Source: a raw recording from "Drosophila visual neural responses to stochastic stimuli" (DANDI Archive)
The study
The authors altered ion channel expression in single cell types of the fly motion-detection circuit, to ask how the timing of excitatory and inhibitory inputs sets the speed tuning of motion detection. T4 cells (direction-selective, light edges) receive excitation from Mi1 and Tm3 and inhibition from Mi4 and CT1.

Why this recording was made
It is one of many from the same set-up, including control flies and flies overexpressing the potassium channel slowpoke in Mi1, collected to measure neural responses to visual stimuli. Here a living female fly expresses the bacterial sodium channel NaChBac in Mi1. Mi1 axons in the optic lobe are imaged by two-photon microscopy (930 nm) with GCaMP6f, brighter when calcium rises. One greyscale fluorescence panel. The clip is an excerpt (raw frames 5069-5848 of 11577), 4 raw frames averaged per movie frame, about 0.31 s apart, 0 to 59.69 s, assuming the stated 13 Hz (a header says 3 Hz, taken as an error). Averaging hides faster changes. Visual stimuli were used in the session, but what was shown during this clip is not stored. Contrast is fixed, with 1 px smoothing; frames appear already motion-corrected, so jumps or black margins may be artefacts; stripes or uniform flicker are probably stray stimulus light. Scale and orientation unknown. Not chosen for content; it may be uneventful.
Question for the movie: does fluorescence in the Mi1 axons change during the minute and, if so, where, when, and together or independently?

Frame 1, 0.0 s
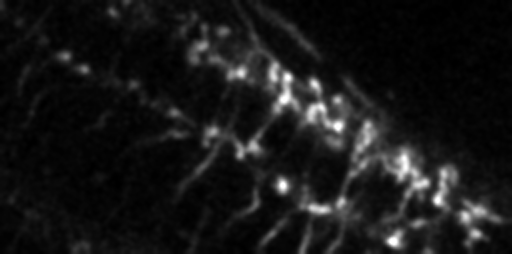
Mi1 neurons repeat once per column across the fly's medulla, so each samples one point of visual space. In other work, a light increment hyperpolarises the lamina neuron L1, which releases less inhibitory glutamate. Mi1 is thereby freed to depolarise, admits calcium and releases acetylcholine onto T4 dendrites in layer M10, as one of T4's fast excitatory inputs. Here Mi1 also carries NaChBac, a bacterial sodium channel that inactivates slowly, so it could amplify or prolong depolarisation and shift when excitation reaches T4 relative to inhibition from Mi4 and CT1. GCaMP6f reports the calcium that follows, not voltage itself.

The Mi1 processes form two tiers of knotted, varicose arbors: one along the neuropil edge and a sparser one deeper, with thin neurites running between them and further inward. Mi1 normally branches in M1, M5 and M9–10, so these tiers are probably M1 and M5, with the terminals that contact T4 mostly dim or outside the plane.

The varicosities already outshine the neurites, but one frame cannot separate high calcium from more indicator or more membrane in focus. It is therefore only a reference: activity must appear as change, shared across columns or confined to some of them.

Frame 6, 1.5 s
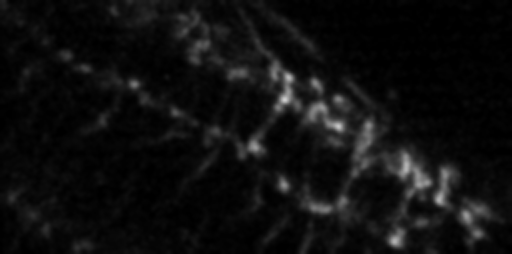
Mi1 calcium probably falls together across the columns in view during the last 0.6 s. From 0.9 s the varicosities of both tiers lose about a third of their signal and the neurites joining them dim with them, with no front passing from one column to the next. In other work Mi1 responds to local brightness, so a simultaneous drop would fit a change seen by many columns at once, such as darkening or the end of a light response that left L1 free to release glutamate again. GCaMP6f can lose signal over a few hundred milliseconds, so this pace is plausible and says little about whether NaChBac prolonged the depolarisation.

The alternative is brain movement in depth. A few deeper-tier varicosities on the sparser flank hold their signal or become clearer, which suggests that the plane shifted slightly. The inward neurites lose about half of theirs, more than the varicosities; that could be focus, or faster calcium clearance in thin axons. A recovery in the same structures would be stronger evidence for calcium.

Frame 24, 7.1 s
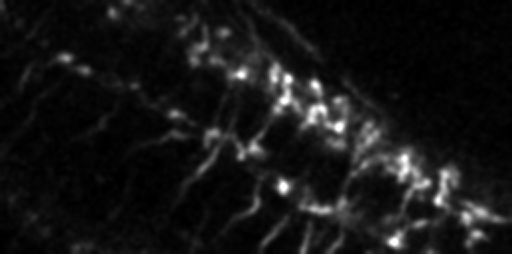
Mi1 calcium probably rises across many columns together. The varicosities keep dimming to a low that lasts from about 3.4 to 5.5 s, then brighten steeply from about 5.8 s, reaching half of the rise near 6.1 s and more than twice their low level by 7.1 s. Both tiers and the neurites between them take part, with no visible front passing across columns. The same knots recover in nearly the same shape and slightly exceed their 1.5 s level several times over the noise of the low, which is the evidence that was missing, so the earlier fall was probably largely calcium too.

A shared brightening seen by many columns, relieving L1 inhibition, would fit, but the stimulus is unknown. The slow last part of the fall could reflect the stimulus, calcium clearance or NaChBac, and this clip cannot separate them. Inward neurites brighten at least as early as the knots, so the rise probably reaches axons heading toward deeper layers.

The thin processes beyond the neuropil edge gain about half as much again, but more slowly than the knots, as if calcium there follows late. One deeper-tier varicosity of the sparser flank, bright at 1.5 s, stays dim at 7.1 s. Neither fits a uniform gain change, and the latter suggests that focus still contributes.

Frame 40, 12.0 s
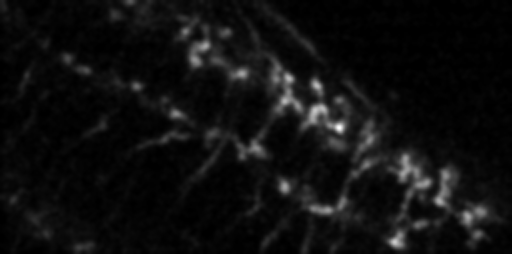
Mi1 calcium probably stays high for about 4 s after the rise, then falls across many columns at once. From 7.1 to 11.1 s the central columns and those on the brighter flank hold a near-plateau in both tiers, climbing slightly if anything. By 12.0 s their varicosities and connecting neurites have lost about a third of their signal together, with no visible front and most of the drop within one 0.3 s step after 11.1 s. The outer knots keep their shape while losing signal, which favours lower calcium. The thin processes beyond the neuropil edge, which had brightened further during the plateau, start to dim too but lose less so far, as a slower compartment would. Continued or repeated light drive could hold Mi1 up, and slowly inactivating NaChBac could help sustain it, but without the stimulus or a control neither can be assigned.

The sparser flank seems to act independently: its deeper-tier varicosities peak near 8.0–8.6 s and dim by 9.5 s while the others stay bright. However, deep spots appear alongside that peak, and at 12.0 s some outer arbors there brighten as the rest fall. Tilt or depth movement therefore probably explains much of this local difference and part of the final fall.

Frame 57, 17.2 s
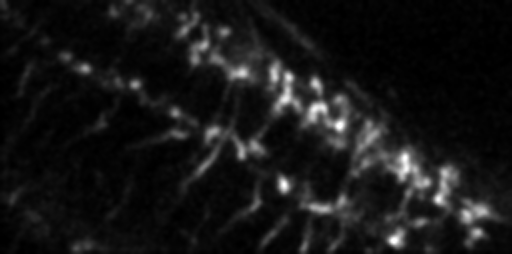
Mi1 calcium probably falls and then rises again across many columns, repeating the earlier cycle. The central columns and those on the brighter flank dim gradually in both tiers from 12.0 s to a low reached by 14.5 s and held to about 15.4 s. They start to brighten after 15.7 s, are well up by 16.3 s and reach the high level by 17.2 s, with no visible front. The same knots return in nearly the same shape. The thin processes beyond the neuropil edge gain as well, by about half to double, but reach half of their rise roughly 0.8 s after the knots, so calcium probably rises more slowly there. This steep rise comes about 10 s after the last one, which could mean a repeated light stimulus, but two rises do not establish a rhythm. GCaMP6f alone decays too quickly to explain a tail of about 3 s, so drive or calcium probably declined slowly; a NaChBac contribution cannot be separated.

The sparser flank's deeper tier again differs, brightening at 15.1–15.4 s when the other columns are low, dimming in part by 16.3 s and flaring strongly at 16.9 s. Side branches and deep spots strengthen with these flares, so tilt or depth movement remains likelier than independent Mi1 activity.

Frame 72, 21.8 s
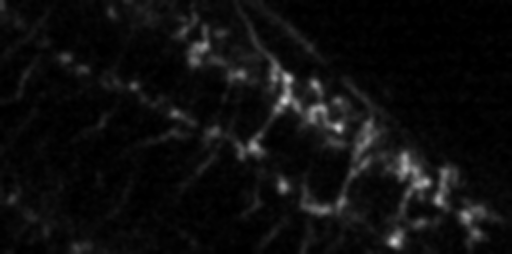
Mi1 calcium probably stays high across many columns for about 4 s, then falls in most of them together. The central columns and those on the brighter flank hold a near-plateau in both tiers from 17.2 to 20.9 s, apart from single-frame dips such as those at 18.2 and 20.3 s, too brief to interpret. By 21.8 s their varicosities, connecting neurites and inward neurites have dimmed, the inward neurites slightly ahead of the knots, with no visible front between columns. Similar falls came near 1 s and 11–12 s, so three falls and two rises now fit a cycle of about 10 s, roughly half of it high. That strengthens the case for a periodic visual stimulus, though an internal or movement rhythm remains possible, and NaChBac's share cannot be judged.

The thin process entering from beyond the edge stays clear as the knots dim. It had been brightening through the plateau, so it probably follows the same calcium change with a delay, although a small focus shift could add to this. The sparser flank flickers separately, with deep spots appearing at 18.8 s, so movement still explains it best.

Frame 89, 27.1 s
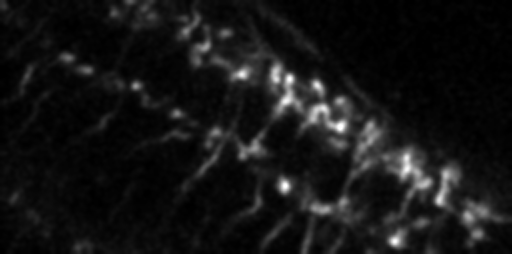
Mi1 calcium probably completes a third cycle, fading through a slow tail and then rising steeply across many columns at once. In the central columns and those on the brighter flank, both tiers fade unevenly from 21.8 s to a low near 24.6–25.2 s, then brighten sharply from about 25.8 s and further by 27.1 s, with no visible front. The same knots return in nearly the same shape. The outermost processes beyond the edge about double from their own low, while the one entering the neuropil has hardly recovered by 27.1 s, so these fibres lag the knots; a uniform gain change or stray light would have lifted all of them at once.

Steep rises now begin near 5.8, 15.7 and 25.8 s. Such regular spacing makes a periodic, widely seen light stimulus the likeliest drive, through rhythmic relief from L1 inhibition, although its timing is not stored. The slow tail still cannot be assigned to stimulus, calcium clearance or NaChBac.

The sparser flank's deeper tier brightens slightly at 24.6 s with deep spots, again suggesting movement. By 27.1 s it brightens with the other columns, so it probably shares this calcium rise.

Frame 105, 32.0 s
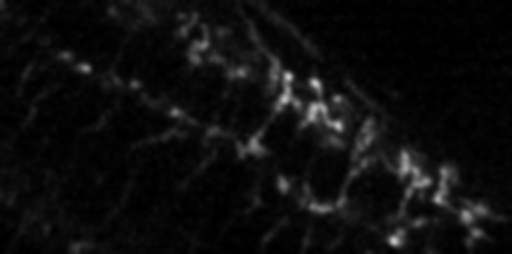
Mi1 calcium probably holds a third plateau and then falls across many columns together. From 27.1 to 31.1 s the varicosities in both tiers stay high, apart from a one-frame dip at 27.4 s that looks like movement, since the sparser flank flares in the same frame. Some central outer knots are brightest at 31.1 s, just before the drop, so those arbors show no clear adaptation. In other work Mi1 calcium answers a 5 s light step with a transient that settles to a lower, sustained plateau (PMC6845231, PMC13211874). Five seconds of high calcium therefore does not itself require NaChBac; what differs here is that no early peak stands above the plateau. NaChBac or ongoing drive could flatten the response, but no control is shown.

By 32.0 s most knots and inward neurites have dimmed, with no visible front and most of the loss within 0.9 s. Falls now recur near 1, 11–12, 21–22 and 31–32 s, strengthening the 10 s cycle.

The processes beyond the edge brighten through the plateau and are dimming by 32.0 s, losing a similar share of their signal. The sparser flank's deeper varicosities change unevenly, some holding and others dimming. Brain movement may therefore overlie the cycle locally.

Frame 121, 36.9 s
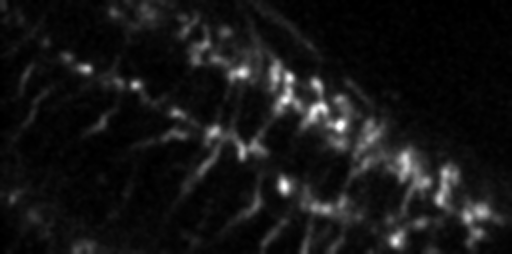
Mi1 calcium probably completes a fourth cycle, its fast initial fall tailing into a slower decline before a steep shared rise. Varicosities in both tiers fade unevenly to a low near 35.7 s, are recovering by 36.0 s and brighten sharply by 36.9 s, with no visible front across columns. The same outer knots keep their shape throughout. The processes beyond the neuropil edge gain too, but reach half of their rise about half a second after the knots, which again fits calcium better than a gain change.

Rises now begin near 5.8, 15.7, 25.8 and 35.7 s, strongly supporting a periodic drive shared by many columns, most simply a repeated light stimulus. The slow tail outlasts GCaMP6f decay, but waning drive, slow calcium clearance and NaChBac remain inseparable.

The sparser flank's deeper varicosities dim after 32.0 s, with one brief flare near 33.2 s, and recover by 36.9 s with the rest, so movement does not cover all their changes; they probably share the cycle. Inward neurites are dim at 35.4 s and have almost fully brightened by 36.3 s, slightly ahead of the knots, which supports a calcium rise in axons heading toward deeper layers.

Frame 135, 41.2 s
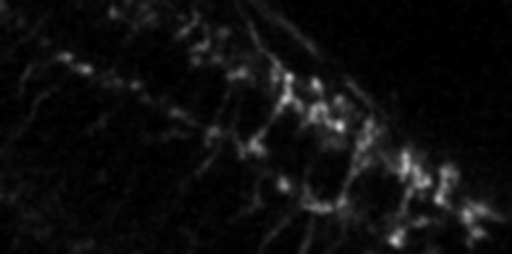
Mi1 calcium probably holds a fourth plateau for about 4 s and then falls abruptly across many columns. From 36.9 to 40.6 s the knots of the central columns and those on the brighter flank stay high in both tiers, apart from brief dips at 37.8 and 40.0 s. By 41.2 s most have dimmed, along with one isolated deeper varicosity; the inward neurites fall slightly earlier, and no front crosses the columns. This fifth fall again comes about 10 s after the last, as expected if a periodic light drive ends and L1 inhibition returns. So much loss within 0.6 s fits GCaMP6f decay after calcium entry largely stops, so any NaChBac-prolonged entry probably does not hold the whole response up for seconds; it could still contribute to the slower tail.

The processes beyond the edge, still brightening late in the plateau, have lost only a quarter or less by 41.2 s, less than the knots, so their calcium probably falls with a delay. The sparser flank's deeper varicosities flicker during the plateau, dimming at 37.5 and 39.7 s while the other columns hold, so movement still overlies the shared cycle there and may exaggerate this fall.

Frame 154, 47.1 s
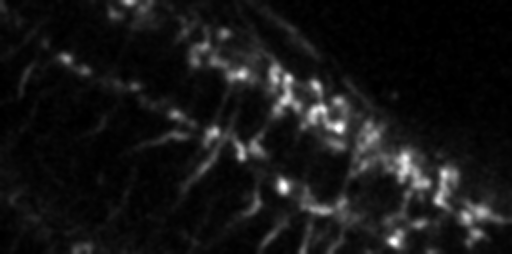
Mi1 calcium probably completes a fifth cycle, falling, lingering low and then rising steeply across many columns. Most varicosities fade further to about 43.1 s and stay low through 45.5 s, with only a small, uneven recovery in central knots at 44.3 s. By 46.2 s they are climbing clearly, and by 47.1 s the same knots exceed their 41.2 s level. The rise again comes about 10 s after the last, as a periodic light drive through relief from L1 inhibition would predict. The outermost processes beyond the edge also gain but more slowly, and the one entering the neuropil has hardly recovered by 47.1 s, so they lag rather than follow a uniform gain change.

This onset is less uniform than before: central outer knots and the isolated deeper varicosity are already bright at 46.2 s, while the brighter flank catches up only by 47.1 s. Columns might be driven at slightly different times, but tilt is probably involved, because the flank is dimmest at 45.2 s after the sparser flank's deeper varicosities flare at 44.3–44.9 s. The inward neurites rise mainly at 46.2 s, about a third of a second ahead of the average knot, as in the previous rise, which supports axonal calcium.

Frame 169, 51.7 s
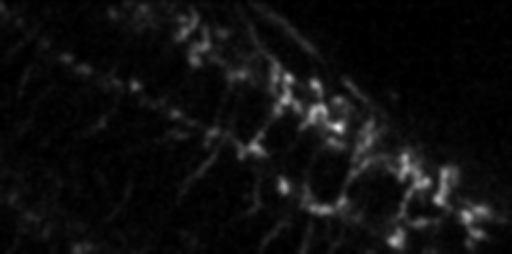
Mi1 calcium probably holds a fifth plateau and then falls across many columns together, the sixth fall in a cycle of about 10 s. From 47.1 to 50.2 s the varicosities of the central columns and the brighter flank stay high in both tiers, with a brief dip at 48.3 s, and several central outer knots are brightest near 50.2 s, so again there is no clear adaptation. Signal starts to drop by 51.1 s and falls further by 51.7 s, in knots, connecting neurites and the isolated deeper varicosity alike, with no visible front. This is what the end of a periodic light drive, with L1 inhibition returning, would predict. NaChBac could support the sustained phase, but no control is shown.

The processes beyond the neuropil edge brighten through the plateau and dim by 51.7 s as well, reaching half of their fall slightly after the knots. They therefore probably carry the same calcium signal, slowed.

The sparser flank's deeper varicosities flare at 48.6 s with deep spots, while central knots dim slightly, which suggests tilt. By 51.7 s most of them are low with the rest, so they probably share the fall.

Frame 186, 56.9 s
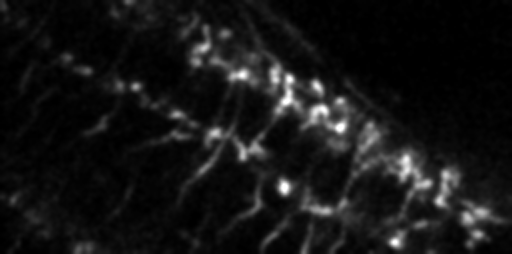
Mi1 calcium probably completes a sixth cycle, falling, staying low and then rising steeply across many columns. Most central and brighter-flank varicosities lose signal by 52.6–53.5 s, are lowest at 55.1 s after a small, uneven lift, then brighten by 56.0 s and much further by 56.9 s, with no visible front. The processes beyond the neuropil edge leave their low as well, but reach half of their rise about 0.7 s after the knots, so a uniform gain change does not explain the rise. Six rises about 10 s apart fit a periodic light drive through relief from L1 inhibition; NaChBac's share stays unresolved.

The trough is probably deepened by tilt: at 55.1 s, as the brighter flank blurs, the sparser flank's knots and side branches are bright, and one outer knot there dims by 56.9 s while other columns climb. Similar flares came at some earlier lows but also during plateaus, as at 8.3, 16.9 and 48.6 s, so this movement does not look locked to the cycle. Central inward neurites, dim at 55.1 s, now brighten slightly ahead of the varicosities, strengthening the case for axonal calcium.

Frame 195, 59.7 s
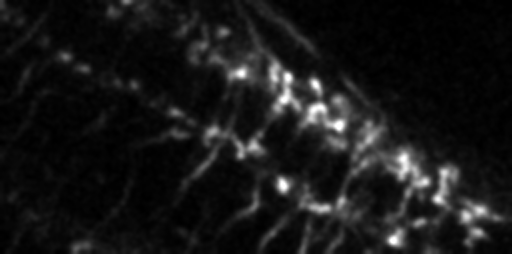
Mi1 calcium probably holds a sixth plateau to the end of the clip. From 56.9 to 59.7 s the central and brighter-flank varicosities in both tiers, including the isolated deeper one, keep or slightly raise their signal. The fall expected near 61 s lies outside the clip.

The processes beyond the neuropil edge keep brightening meanwhile, which fits the slower calcium rise they showed in each cycle. The sparser flank weakens unevenly: its deeper varicosities dim at 57.8 s, recover at 58.5 s and are low by 59.7 s, when its outer knots and a side branch have also faded. Tilt explains this better than independent Mi1 activity.

Over the minute, Mi1 processes therefore change mainly together, in both tiers and in the neurites leading inward, with six rises and six falls about 10 s apart. A periodic, widely seen light stimulus acting through L1 is the likeliest cause; movement adds local flicker, but the sideways position of the tissue hardly differs between high and low phases. Without stimulus timing or a control, neither NaChBac's effect nor the timing of excitation reaching T4 can be judged, and the M9–10 terminals were not clearly seen.

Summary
Mi1 neurons repeat once per medulla column and carry light-increment signals to T4. In other work, light hyperpolarises L1, relieving Mi1 of glutamatergic inhibition; Mi1 then depolarises, admits calcium and releases acetylcholine onto T4 dendrites in M10. Here NaChBac could amplify or prolong that depolarisation, although in Kenyon cells it lowered excitability (PMC12487611). GCaMP6f reports the slower calcium that follows.

The varicosities form two tiers, probably M1 and M5. Their calcium probably fell near 1 s, then cycled every 10 s. Steep rises began near 5.8, 15.7, 25.8, 35.7, 45.8 and 55.5 s; each high phase lasted about 5 s; falls came near 11–12, 21–22, 31–32, 41 and 51 s, dropping fast before a slower decline. The last plateau continued to 59.7 s. A periodic, widely seen light stimulus is the likeliest drive, though its timing is not stored. Clips from four other flies, two with NaChBac and two with slowpoke, show the same 10 s cycle, at nearly the same phase counted from the start of each recording. That points to an imposed schedule rather than an internal rhythm or NaChBac. The one control clip is too dim and unsteady to compare.

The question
Largely answered. Fluorescence clearly changes, mainly together, two- to threefold in both tiers of the central columns and brighter flank. The knots are bright at 0.0, 47.1 and 59.7 s and dimmer at 12.0 and 32.0 s, while keeping nearly the same shape. No front crossed the columns, although averaging to 0.31 s would hide short delays. Compartments differ slightly: inward neurites rise about 0.2 s and fall about 0.4 s ahead of the knots, while processes beyond the neuropil edge also change about twofold but lag by roughly 0.2–1 s. Such differences, and sparser-flank side branches that hardly cycle, argue against uniform gain or stray light. The sparser flank flickers separately, probably through tilt, but its deeper varicosities are on average brighter in the high half. Calcium is therefore the probable main cause, with focus adding local changes.

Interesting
First, Mi1 calcium stays high for about 5 s per cycle and climbs slightly, with no early peak. In other work, 5 s flashes give Mi1 a transient and then a lower plateau (PMC6845231, PMC13211874). Both slowpoke clips also show responses without a dominant early peak, and one NaChBac fly shows an early peak, so the shape cannot be credited to NaChBac. I am fairly sure of the plateau, unsure of its cause. Identical light steps in control and NaChBac flies, with voltage imaging, would separate these.

Second, the fall has two phases: a drop within about 0.6–0.9 s, then a decline of up to 3 s. Calcium entry may largely stop while slow clearance, waning drive or residual NaChBac current leaves a tail. Another NaChBac fly has a similar tail, a third hardly any, so confidence in a NaChBac role is low. Faster imaging with a calcium-insensitive red marker could exclude focus.

Third, calcium probably follows different time courses along the cell: fastest in thin inward axons, slowest in the processes beyond the edge, perhaps fibres leading to cell bodies, where channels are sparse. A slow depth drift within each cycle could mimic the lag. Confidence is moderate, because the order recurs at all six rises and six falls. Single-cell labelling with volumetric imaging could decide.

